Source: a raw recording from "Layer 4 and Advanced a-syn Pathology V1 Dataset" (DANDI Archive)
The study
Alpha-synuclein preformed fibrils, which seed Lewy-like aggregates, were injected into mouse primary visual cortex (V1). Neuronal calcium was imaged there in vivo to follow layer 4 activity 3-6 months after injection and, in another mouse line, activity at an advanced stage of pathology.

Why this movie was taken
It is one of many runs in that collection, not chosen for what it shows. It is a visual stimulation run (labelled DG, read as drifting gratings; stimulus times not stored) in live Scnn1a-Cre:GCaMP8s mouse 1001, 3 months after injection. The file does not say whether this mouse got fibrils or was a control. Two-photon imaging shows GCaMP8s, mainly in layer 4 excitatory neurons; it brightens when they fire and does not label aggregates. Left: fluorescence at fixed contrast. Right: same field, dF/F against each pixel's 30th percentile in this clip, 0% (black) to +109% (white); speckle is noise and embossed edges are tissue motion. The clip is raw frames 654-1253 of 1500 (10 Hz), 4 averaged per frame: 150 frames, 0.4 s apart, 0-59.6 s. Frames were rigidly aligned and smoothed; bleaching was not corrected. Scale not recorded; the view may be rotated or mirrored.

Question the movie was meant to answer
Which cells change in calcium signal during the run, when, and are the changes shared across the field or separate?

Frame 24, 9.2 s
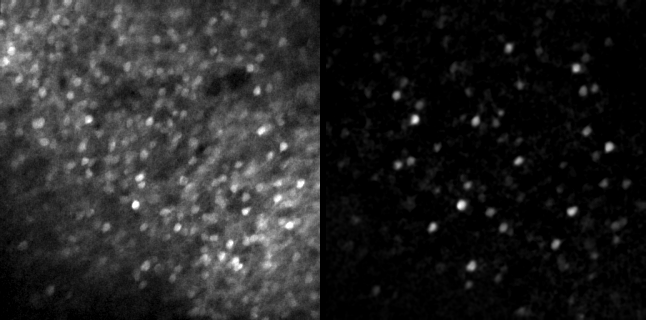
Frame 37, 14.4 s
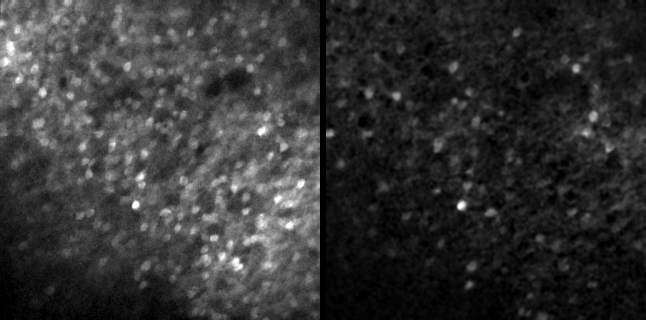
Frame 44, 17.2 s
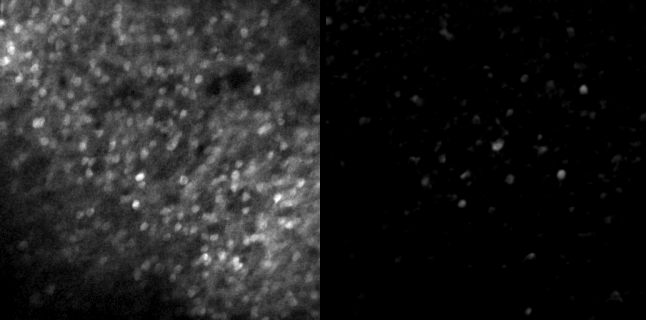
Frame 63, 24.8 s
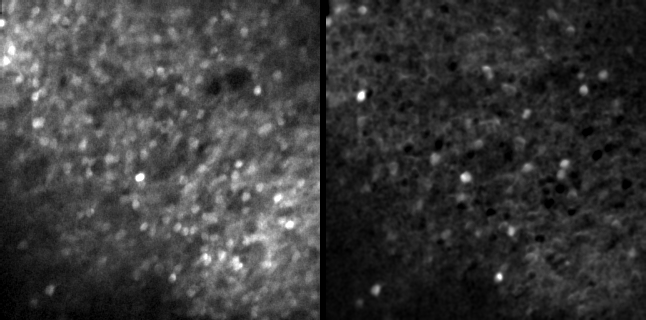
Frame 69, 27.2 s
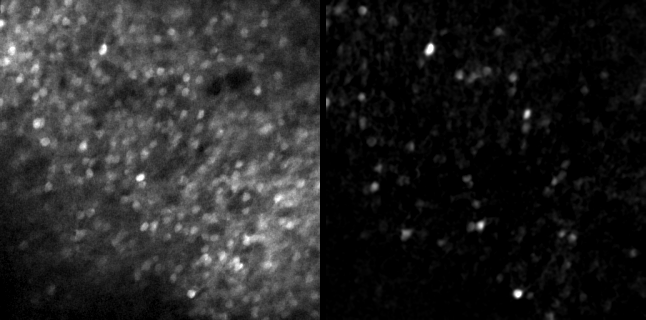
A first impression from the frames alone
A layer 4 set active at about 7-11 s seems to return at about 36-44 s after a long silence. Seen: several somata at matching positions are active in both periods. They include the soma below the gap and its lower partner (6.8-10.0 s, together again at 41.6-44.0 s), one of the pair beside the gap (to 10.0 s, again 41.6-43.2 s), a cell nearer the field edge (9.2-11.6 s, again from 36.8 s) and one lower cell (8.4-11.6 s, again 35.6-43.2 s). Most are weak or absent at 20.4-32.0 s. Known: neurons with similar tuning respond together when their preferred stimulus repeats. Inference: this may be a repeated grating or a recurring internal ensemble. The notes stress turnover and do not link the two periods. The match was made by eye, and other moments about 32 s apart do not match, so no fixed cycle is claimed.

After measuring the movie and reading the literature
Some brain cells fire again; shared pattern unproven
In a mouse's visual cortex, four or five picked neurons are bright at about 7-12 s and again at about 36-44 s, but across 214 cells the overlap is only a few cells above chance, so a returning group is not established.

The claim needs two tests: that the same cells return, and that their overlap exceeds what slow activity and cell excitability give. The first passes for picked cells; the second is borderline. A third, matching stimulus order, cannot be run.

Layer 4 neurons of visual cortex respond to preferred gratings, so a set that is active, falls silent and returns could mark a stimulus shown twice. In mouse 1001, four of six named cells clearly do this: they reach 0.6-1.3 dF/F in both periods and stay near zero at 20-32 s. They are the same cells, because activity is centred at the same place and each soma stays visible when quiet. The edge cell is weak and one lower cell fires during the gap. Three were already active in the first 6 s, so 'quiet at about 17-33 s' is a better description than two isolated periods.

Across 214 cells the windows correlate at -0.11. With cell and window totals held, 22 cells overlap where 16.6 are expected (p=0.043; 0.023-0.093 across five thresholds). Without the six named cells p is 0.056-0.53. Active-quiet-active cells are no commoner than in shifted traces (28 vs 25.4). A return in a minority of cells, under about a quarter, could be missed by correlation. In other movies, distant windows overlap at z>=1.7 in 1, 3, 0 and 0 of 28 pairs in grating runs and 0 of 28 in the spontaneous run, about what chance gives.

A different repeat is clearer. In 5 of 5 grating movies (three mice) the cell pattern recurs every 4.0 s; in the 1 spontaneous movie, from another mouse, it does not. I infer a stimulus cycle, but its times are not stored, one spontaneous movie is a thin control, and whole-field brightness does not peak at 4 s in two of the five. The 32 s similarity here links about 10-16 s with 42-48 s, not the reader's peaks, so a repeated grating is possible but not shown for this pair.

The best account is partial re-use of cells across slow activity epochs. Such blocks also appear in the movie without gratings. What sets the epochs is untested. A 0.3-0.5 px shift overlaps the silence, but somata stay visible, so movement is unlikely to be the main cause.

Recurring V1 ensembles (PMC8376248) and state-dependent similarity (PMC9481246) are established. The record gives no stimulus order, behaviour or injection status, and no source paper was found. Nothing here bears on alpha-synuclein.

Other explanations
(a) Chance pick by eye from 214 cells. For: excess shrinks without the six named cells (p 0.056-0.53) and active-quiet-active counts are at chance. Against: excess positive at all five thresholds. About 20%.
(b) Same grating shown again. For: 4.0 s recurrence in 5 of 5 grating movies; the 32 s tooth ranks 1st in four and 3rd in one; the main movie's best distant pair is about 31 s apart. Against: that pair is 10-15 with 42-46 s, and 32 s similarity is 0.18-0.33 from 10-16 s starts but -0.02 to 0.03 from 6-10 s; the spontaneous movie also ranks 32 s first on a tiny value (0.018); named peaks are mostly 33-34 s apart and outlast single 4 s cycles; no stimulus order stored. About 15%.
(c) Recurring internal ensemble: not excluded; pattern correlation about 0. About 5%.
(d) Movement or focus. For: 0.3-0.5 px shift at about 16-27 s, overlapping the silence; structure correlation slightly lower there (0.953 vs 0.961-0.967). Against: shift at most 0.6 px, correlation 0.94-0.97 throughout, somata visible. About 5%.

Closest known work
Nearest: PMC8376248 (passages opened): ensembles in layer 2/3 of mouse V1, tested by circular shifts and Jaccard similarity, recur spontaneously and under gratings. Same: recurring co-active V1 sets. Differs: layer 2/3, many recurrences, known stimulus. Left as new: nothing established; one possible layer 4 return in one movie.
PMC9481246 (passages opened): similarity of responses to repeated stimuli depends on running and pupil. Differs: mainly natural movies, longer times, behaviour measured.
PMC6971207 (passages opened): Scnn1a-Cre layer 4 imaging with eight grating directions, pseudo-random in blocks. Differs: plasticity question, 3 s on and 5 s gray.
PMC8643497 (passages opened): fibril seeding raises activity and whisking-related synchrony in layer 2/3 of somatosensory cortex. Differs: area, layer, no pattern recurrence.
PMC8397766 (search abstract only): grating responses stable across sessions.

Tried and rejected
Independent shift null (p<0.002) as sufficient proof: breaks shared epochs. Fixed 32 s repeat as cause of this pair: wrong start times. Movement as main cause: unlikely.
4.0 s cadence, results against: whole-field brightness is not strongest at 4 s in two of five grating movies (main 5.3 s, second run 4.6 s), with only 0.05-0.08 of field variance there, close to 0.039 in the spontaneous movie. Other results: cells whose largest 2.5-6 s component is 4.0 s are 36-77% in grating movies and 14% in the spontaneous one, chance 7%. Phase is tighter on the run clock (R=0.80) than on the clip clock (R=0.55), n=5, suggestive only.
Raw-data handling: 4-frame averaging makes 4.0 s exactly 10 clip frames, but the spontaneous clip, made the same way, shows no cadence. Averaging blurs fast events and cannot create a silence of 17 s. The clip is 600 of 1500 raw frames, so repeats outside it are unseen; one plane only. My normalisation over a 60 s clip pushes distant correlations negative, so r near 0 is not strict proof of no return.
Could not be run: stimulus order, running, pupil, fibril versus control, other 900 raw frames.

